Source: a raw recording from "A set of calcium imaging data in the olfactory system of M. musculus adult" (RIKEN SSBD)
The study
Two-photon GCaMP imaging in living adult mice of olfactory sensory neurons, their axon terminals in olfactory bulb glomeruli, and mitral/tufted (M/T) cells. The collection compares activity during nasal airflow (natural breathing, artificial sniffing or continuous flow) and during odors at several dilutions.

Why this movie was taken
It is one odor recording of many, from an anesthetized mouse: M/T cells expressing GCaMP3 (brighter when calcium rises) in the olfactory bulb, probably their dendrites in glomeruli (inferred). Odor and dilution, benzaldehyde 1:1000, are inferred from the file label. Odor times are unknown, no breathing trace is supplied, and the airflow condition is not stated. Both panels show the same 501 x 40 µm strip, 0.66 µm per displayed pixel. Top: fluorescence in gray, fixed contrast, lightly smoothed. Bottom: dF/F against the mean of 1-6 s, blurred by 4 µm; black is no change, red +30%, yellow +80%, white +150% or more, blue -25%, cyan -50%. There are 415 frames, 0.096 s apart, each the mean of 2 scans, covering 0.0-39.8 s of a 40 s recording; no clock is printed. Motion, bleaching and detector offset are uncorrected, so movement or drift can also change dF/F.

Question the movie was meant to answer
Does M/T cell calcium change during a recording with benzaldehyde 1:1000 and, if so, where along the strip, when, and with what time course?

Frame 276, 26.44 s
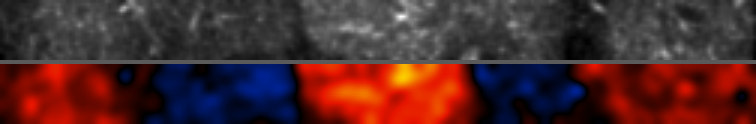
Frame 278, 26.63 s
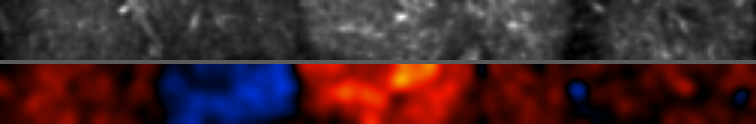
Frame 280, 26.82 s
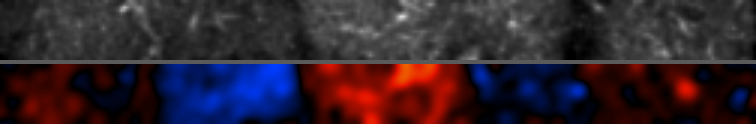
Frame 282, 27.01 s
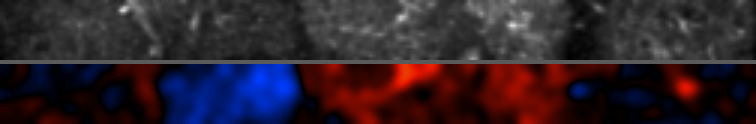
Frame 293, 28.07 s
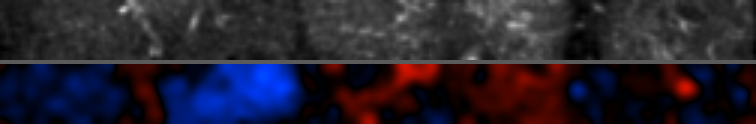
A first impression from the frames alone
After the response one ensemble loses both its resting calcium and its airflow pulses, and regains both over about 12 s. Seen and measured: the block falls to about -14% by 26.8 s, holds until about 30 s, and is near -3% at the end. Its pulses shrink from about 9% to about 1%, then return to about 4% by 33 s and about 6% by 38 s. The territory active at the start keeps pulsing throughout, so airflow probably continues. Bleaching or focus drift would not abolish and restore a rhythm in one bounded territory. Inference: odor silenced the airflow-driven input to this glomerulus, by adaptation of its sensory neurons or by slow presynaptic or periglomerular inhibition. The shared recovery suggests that part of resting M/T calcium is airflow drive.

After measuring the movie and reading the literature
Odor briefly silences one glomerulus's breathing rhythm
In one recording, after a roughly 10-second odor response, one glomerulus-sized patch of mouse olfactory bulb fell below its resting calcium and almost stopped pulsing at the likely breathing rate, then regained most of both over about 12 seconds, while a nearby patch that the odor barely excited kept pulsing.

No blank trial, repeat, airflow trace or axon recording exists here, so the cause is untested; what follows rests on one territory in one trial.

Before the odor response, two territories pulse at about 2.6 Hz, a plausible breathing rate in an anesthetized mouse: the block beside the narrower gap (G2) and one further right (G4). The odor strongly excites G2 and three other territories for about 10 s but raises G4 only slightly. Then G2 drops below its starting level, reaching -15% at 27.9 s, and climbs to about -4% by 39 s. Its pulses, 6.9% per breath before, shrink to 1.1%, near noise, then grow to 3% at 32-34 s and 5.5% at 36-39 s. All 7 column bins in G2 show both losses; none of 4 in G4 does. Recovery is incomplete, and the true depth depends on the unknown black level.

Imaging faults are unlikely. The breath interval is unchanged and G4's pulses grow. Lateral shift predicts a 0.2% change. Frame averaging attenuates the rhythm by only 10%, at all times alike, and other baselines give the same dip. Axial motion could not be measured directly.

The rhythm is lost only where a strong odor response and a rhythm meet, 1 of 1 territory. The returning pulses have roughly their pre-odor phase, unlike the delayed pulses during odor, as if the original drive were restored. A process confined to one glomerulus fits best, perhaps adapted sensory neurons or slow presynaptic inhibition. Shared cAMP signaling for odor and mechanical stimuli makes this plausible (PMC7198493), and nostril plugging independently shows airflow in resting calcium (PMC13116878).

Several measurements weigh against a confident reading. G2 has the smallest of the four odor responses yet the deepest dip. G1 dips slightly without a clear breath rhythm. The dip is deepest beside G3, whose response decays slowly, so lateral inhibition is not excluded. If the indicator's floor is near 65% of resting brightness, falling calcium alone would hide the pulses by the observed amount. Inhibition of the M/T cells themselves predicts the same traces. Parallel recovery therefore does not prove a common airflow drive.

The record names no paper; the probable source, Iwata et al. 2017, could not be opened and may plot this trace. The nearest result opened, PMC4585128, shows reduced odor responses for minutes after a long odor. What remains new is a single-trial loss and return of a glomerulus's no-odor rhythm and resting calcium within about 12 s. It is a lead that needs repeats, blanks and axon imaging.

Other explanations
(a) After-hyperpolarization or slow intraglomerular/granule-cell inhibition of the M/T cells, input intact: about 27%. Predicts the same loss of level and rhythm in one glomerulus; nothing here separates it from reduced input. Weakly against: G5, with a larger response, shows no dip.
(b) Indicator compression: calcium falls and GCaMP3 hides a rhythm that continues: about 15% as the main cause of the pulse loss. Tested in a check. With an indicator floor at or below 40% of resting brightness it predicts pulses of 0.5-0.8 of normal, against 0.16 observed. With a floor near 65% and pulses proportional to calcium it predicts 0.18, in agreement, and by the same formula (my arithmetic) about 0.34 at 30-33 s and 0.69 at 36-39 s against 0.41 and 0.79 observed. The floor is unknown, so this is not excluded. It still needs a cause for the fall in calcium.
(c) Lateral inhibition from the adjacent, slowly decaying G3: about 7%. For: the right side of G2, nearest G3, dips most (-34 to -39% against -13 to -26% on the left, top-panel scale), and G3 is still positive at 27-30 s. Against: the dip outlasts G3's response, G4, also beside G3, is not suppressed, and G2 was excited while G3 was maximal.
(d) Focus drift, motion, bleaching, change of breathing: about 1%. Lateral shift is far too small, the interval is constant, and the effect reverses in one bounded territory. Against this dismissal: axial motion could not be measured directly; breath-locked dy in G2 fell (0.086 to 0.020 px) while dx rose (0.105 to 0.146); and the dark gap x572-588 darkens and stays dark, so some tissue or baseline change occurred, with a different time course.

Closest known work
Nearest opened: PMC4585128 (passages): M/T GCaMP2 glomerular odor responses are reduced after a 30 s odor, attributed to peripheral adaptation, recovering in minutes. Same: odor history lowers a glomerulus's later drive. Left as new: loss and return, within about 12 s, of the no-odor rhythm and resting calcium in one glomerulus, in one trial.
PMC8474650 (passages): M/T adaptation to repeated odor pulses with a bulbar contribution. Differs: no undershoot or rhythm loss in the passages read.
PMC13116878 (opened): basal glomerular calcium falls reversibly with nostril plugging. Supports airflow in resting calcium. Differs: no odor after-effect in the parts read.
PMC7198493 (opened): mechanical and odor responses of sensory neurons share cAMP; OMP-knockout neurons are suppressed for about 4.7 s after one puff, heterozygotes return quickly. Differs: slices, and silencing in the mutant.
PMC7378796 (passages): OSN and M/T sniff-locking. Differs: no odor after-effect in the passages read.
PMC6397952 (passages): M/T cells signaling concentration decreases. Differs: spikes, single-sniff scale.
PMC3610170 (passages): breath-locked M/T signals and habituation. Differs: no post-odor rhythm loss in the passages read.
PMC3578271, PMC3027679, PMC11908152, PMC8127944 (passages): OFF cells, airflow effects, suppression, plumes; none shows this in the passages read.
PMC6666444 and PMC2269541: not available.

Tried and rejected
Lateral shift as cause (at most 0.2% predicted). Breath motion as source of the pulses: whole-strip vertical shift correlates 0.93 with G4 brightness in the pulse band, a real concern, but movements of 0.1-0.2 px are far too small for 7% pulses; local motion in G2 gave a mixed answer (dx up, dy down). Change of breathing rate. Clipping. Noise (pre-odor windows exceed the post-odor value more than fourfold). Choice of baseline, choice of G4 as reference, frame averaging and repeated frames. Size of odor response as predictor of the dip (G2 responds least of the four). Indicator compression: rejected for a low floor, not for a high one. The -14% depth was not accepted as calibrated. The first registration attempt failed on a library argument and was replaced.

